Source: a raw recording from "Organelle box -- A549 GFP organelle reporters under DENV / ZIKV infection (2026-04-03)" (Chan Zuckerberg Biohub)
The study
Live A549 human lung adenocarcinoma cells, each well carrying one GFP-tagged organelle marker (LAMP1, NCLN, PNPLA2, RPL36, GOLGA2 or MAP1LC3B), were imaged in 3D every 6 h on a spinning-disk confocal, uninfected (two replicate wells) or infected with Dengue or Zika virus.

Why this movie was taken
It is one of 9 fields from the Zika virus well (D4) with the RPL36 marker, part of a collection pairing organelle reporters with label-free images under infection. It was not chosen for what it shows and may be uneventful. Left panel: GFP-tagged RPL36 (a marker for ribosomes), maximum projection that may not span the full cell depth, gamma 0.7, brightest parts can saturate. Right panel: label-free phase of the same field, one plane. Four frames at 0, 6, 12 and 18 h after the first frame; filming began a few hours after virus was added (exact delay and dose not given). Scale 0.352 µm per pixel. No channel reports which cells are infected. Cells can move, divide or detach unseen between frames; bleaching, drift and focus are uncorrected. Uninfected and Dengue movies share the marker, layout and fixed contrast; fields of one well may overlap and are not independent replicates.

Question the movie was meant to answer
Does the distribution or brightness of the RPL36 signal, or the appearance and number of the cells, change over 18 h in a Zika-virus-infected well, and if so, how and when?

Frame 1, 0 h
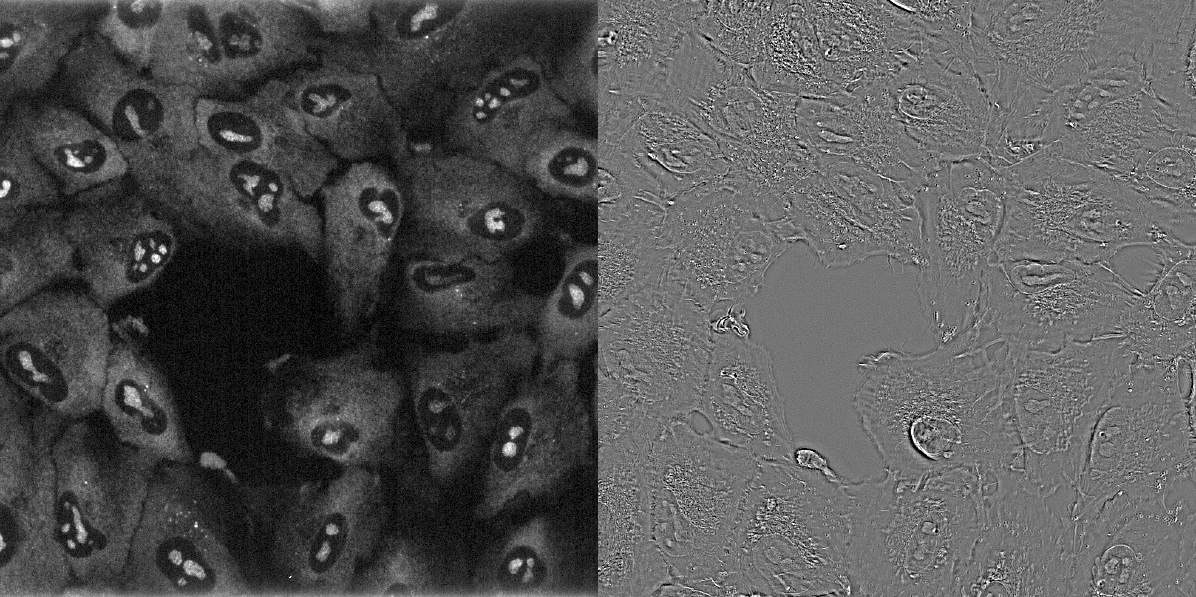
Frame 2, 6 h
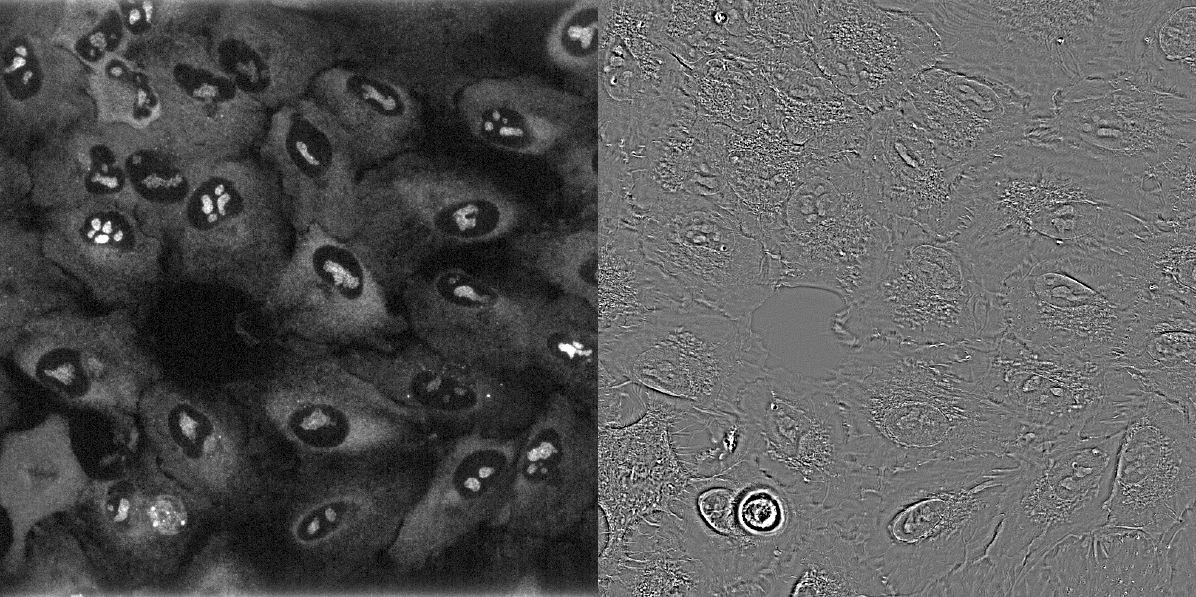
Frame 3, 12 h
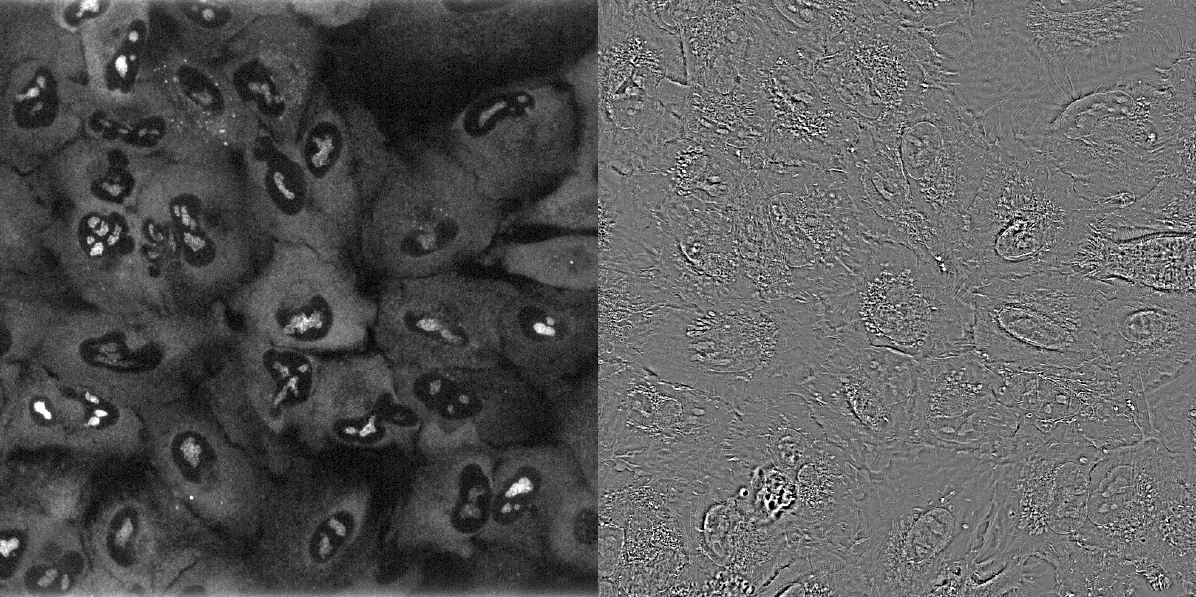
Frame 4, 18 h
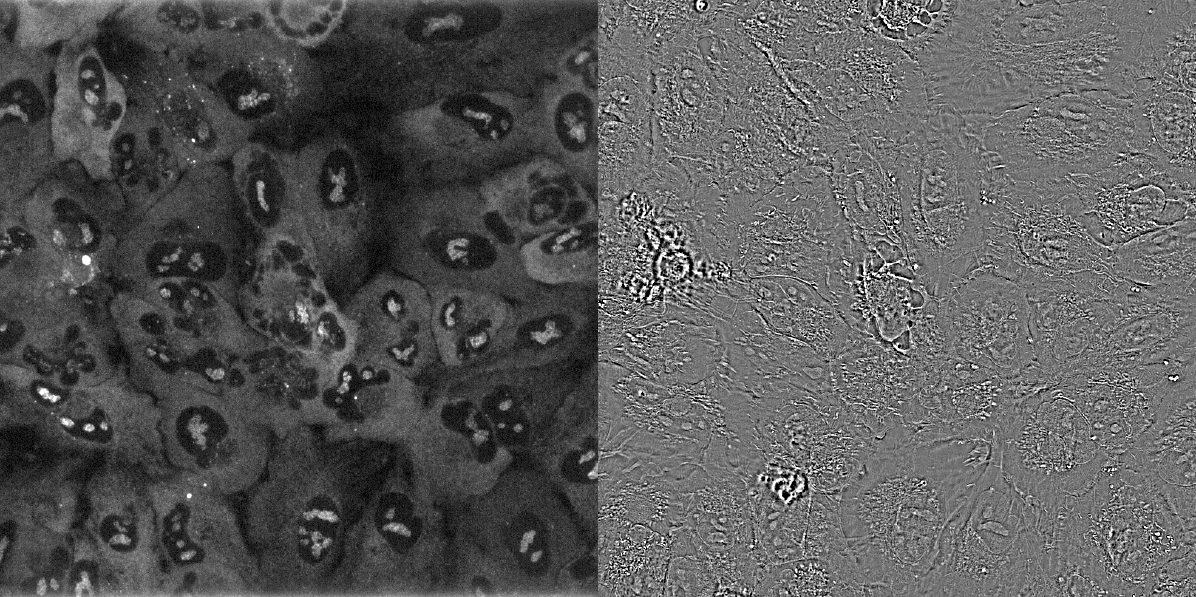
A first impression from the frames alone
Smooth, refractile-bordered compartments exclude RPL36, many of them along the cell margin. Seen: in the former-gap cell, dark compartments without nucleoli line much of the cell margin around a ribosome-rich centre, and the cell is refractile in phase. Known: Zika can produce ER-derived vacuoles before a paraptosis-like death (PMC6971992). Inference: these are swollen vacuoles, but macropinosomes or swollen endolysosomes would exclude ribosomes equally well, and a peripheral position fits those at least as well as perinuclear ER. The ER origin should not be assumed.

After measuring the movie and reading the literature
Clear pockets ring two cells late in filming
At 18 hours, three cells in one Zika-exposed field contain several walled pockets empty of ribosomes, arranged as a ring in two of them; they may be swollen vacuoles, but the images cannot show what the pockets are or whether the virus caused them.

The deciding tests, a DNA stain, ER and lysosome markers, a fluid-phase tracer, an infection marker and 3D stacks, cannot be run on these files. What the pockets are, and whether virus matters, is therefore untested.

What is seen is narrower than the first description. By 18 h, three cells in one of six movies hold ribosome-poor, walled pockets. In two of the three, at the former gap and the top edge, the pockets form a ring between a granular core and an outer band of cytoplasm; in the third most hug the nucleus. Of 14 pockets marked by hand, 10 are smooth in phase. The two channels agree: displacing the pocket positions by 8-26 px nearly doubles the phase roughness, from 23 to 44, and no displacement matched the true position. No such pockets were seen near these sites at 12 h, with uncertain tracking. Depth and smoothness alone are not special, since other dark places in the frame, nuclei and gaps included, are similar. The centre is not clearly richer in ribosomes than the rim, and only the top cell is strongly refractile.

The likeliest reading, at about 45%, is large vacuoles in stressed cells. A ribosome marker cannot say whether they come from ER, macropinosomes or endolysosomes, so the first reader was right not to assume ER. Two rivals remain serious. In one cell of three, core and rim each have a nucleus, so a cell may lie in or on another; the maximum projection could also stack two cells into that picture. Several chambers and no clear crescent nucleus argue against classic entosis. Alternatively the pockets are gaps beside a contracting cell: uninfected fields show walled spaces of this sort. A brighter band lies outside all 14 pockets but could belong to a neighbour, and pocket signal overlaps the darkest parts of the same frame, which weakens my case against gaps. Nuclear fragments are less likely.

Nothing ties this to Zika. The ring was absent from all five other movies opened, two of them from the same well, with a partial form in one of those two. Counts of dark blobs rose in uninfected fields too, and a stricter detector was insensitive.

No paper accompanies the data. The nearest paper opened, a review, already reports ER-derived vacuoles in Zika-infected cells; vacuoles are also reported in infected neural progenitors and myoblasts, and A549 make vacuoles under a drug without virus. What is left as new is only the ring arrangement in two cells.

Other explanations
1. Cell-in-cell, or a rounded cell in or on a neighbour, with the pockets as the space around it (about 25%). For: core/rim layout; in the gap cell (1 of 3) separate core and rim nuclei, only the core one visible in the phase plane. Against: several septated chambers; no clear crescent outer nucleus; no second nucleus found in the other 2 cells (one cut by the field edge). Untested: 3D membrane label.
2. Extracellular gaps between a contracting cell and its neighbours (about 20%). For: an uninfected contracting cell shows bright-walled smooth spaces at its margin (uninfected1_8, 12 h, ~470,240), and another uninfected site at 6 h does too; pocket GFP overlaps the darkest parts of the field; the bright band outside a pocket could be a neighbour. Against: the rim in the top cell is smooth and continuous with the cell by eye; the uninfected gaps are larger and darker (0.021-0.024).
3. Nuclear lobes or fragments (about 7%). For: lobed nuclei are common in this field; pocket darkness and phase smoothness overlap those of other dark minima, nuclei included. Against: thick bright walls, whereas two dark lobed clusters at 60,365 and 285,395 have none. Untested: DNA stain.
4. Projection or reconstruction artefact (about 3%). The maximum projection can stack two cells at different heights and so could produce the core/rim appearance and the 'two nuclei', but it would fill holes rather than create them. The single-plane phase independently shows the walls, though its reconstruction may exaggerate their brightness. Displacement of the channels destroys the match.

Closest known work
Nearest paper opened: PMC6971992, a review stating that Zika causes extensive ER-derived vacuoles and paraptosis-like death, citing Monel 2017. Same: large vacuoles in Zika-exposed cells. Differs: ER origin was established there by the cited work; no marginal ring and no RPL36 in the passages read. Left as new: only the ring arrangement, in 2 cells, seen with a ribosome marker in A549.
Monel 2017, PMC5470047: tried, not available, known only through citing papers.
PMC9555206 (passages opened): 217 of 247 Zika-positive neural progenitors had vacuoles. Differs: cell type, infected cells identified.
PMC7508361 (passages opened): strong vacuolization in Zika-infected myoblasts at 48 h by electron microscopy.
PMC9431523 (passages opened): Zika cytopathic effect in A549 by impedance and light microscopy; no vacuoles mentioned in the passages returned.
PMC9267113 (passages opened): A549 form Lucifer-yellow-filled vacuoles under a drug, without virus.
PMC7563411 (passages opened): criteria for entosis, met only partly here.

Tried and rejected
- Missing tests: NCLN and LAMP1 wells, DNA, dextran and 3D stacks are not in this set. Four of the nine other listed movies were not opened (limit five).
- Automatic count of dark blobs without nucleoli: ZIKV_4 rises 8, 16, 21, 42, but uninfected2_1 (1, 6, 9, 17) and uninfected1_8 (9, 18, 20, 21) rise too, and many hits are cell borders or nuclear lobes. Not evidence for virus.
- Joint GFP-dark/phase-smooth/bright-edge detector: 7 hits in ZIKV_4 at 18 h, 0-3 in any other frame; by eye only 4 of the 7 are pockets, and it missed the visible ZIKV_3 pockets. Low sensitivity, tuned after seeing the target.
- Random-site null: circular, because pockets were chosen for darkness. The local-minima comparison goes against depth or smoothness alone as distinguishing features.
- Pocket GFP above bare medium: not upheld within the same frame.
- Rim test: 14 of 14 have a brighter band outside, but it cannot separate the cell's own rim from a neighbour.
- Core versus rim GFP as a test of one or two cells: inconclusive.
- ZIKV_0 6 h hit (328,532): a round bead beside a lobed dark nucleus, not a ring. DENV_3 18 h (143,370): small dark phase granules without matching GFP pockets.

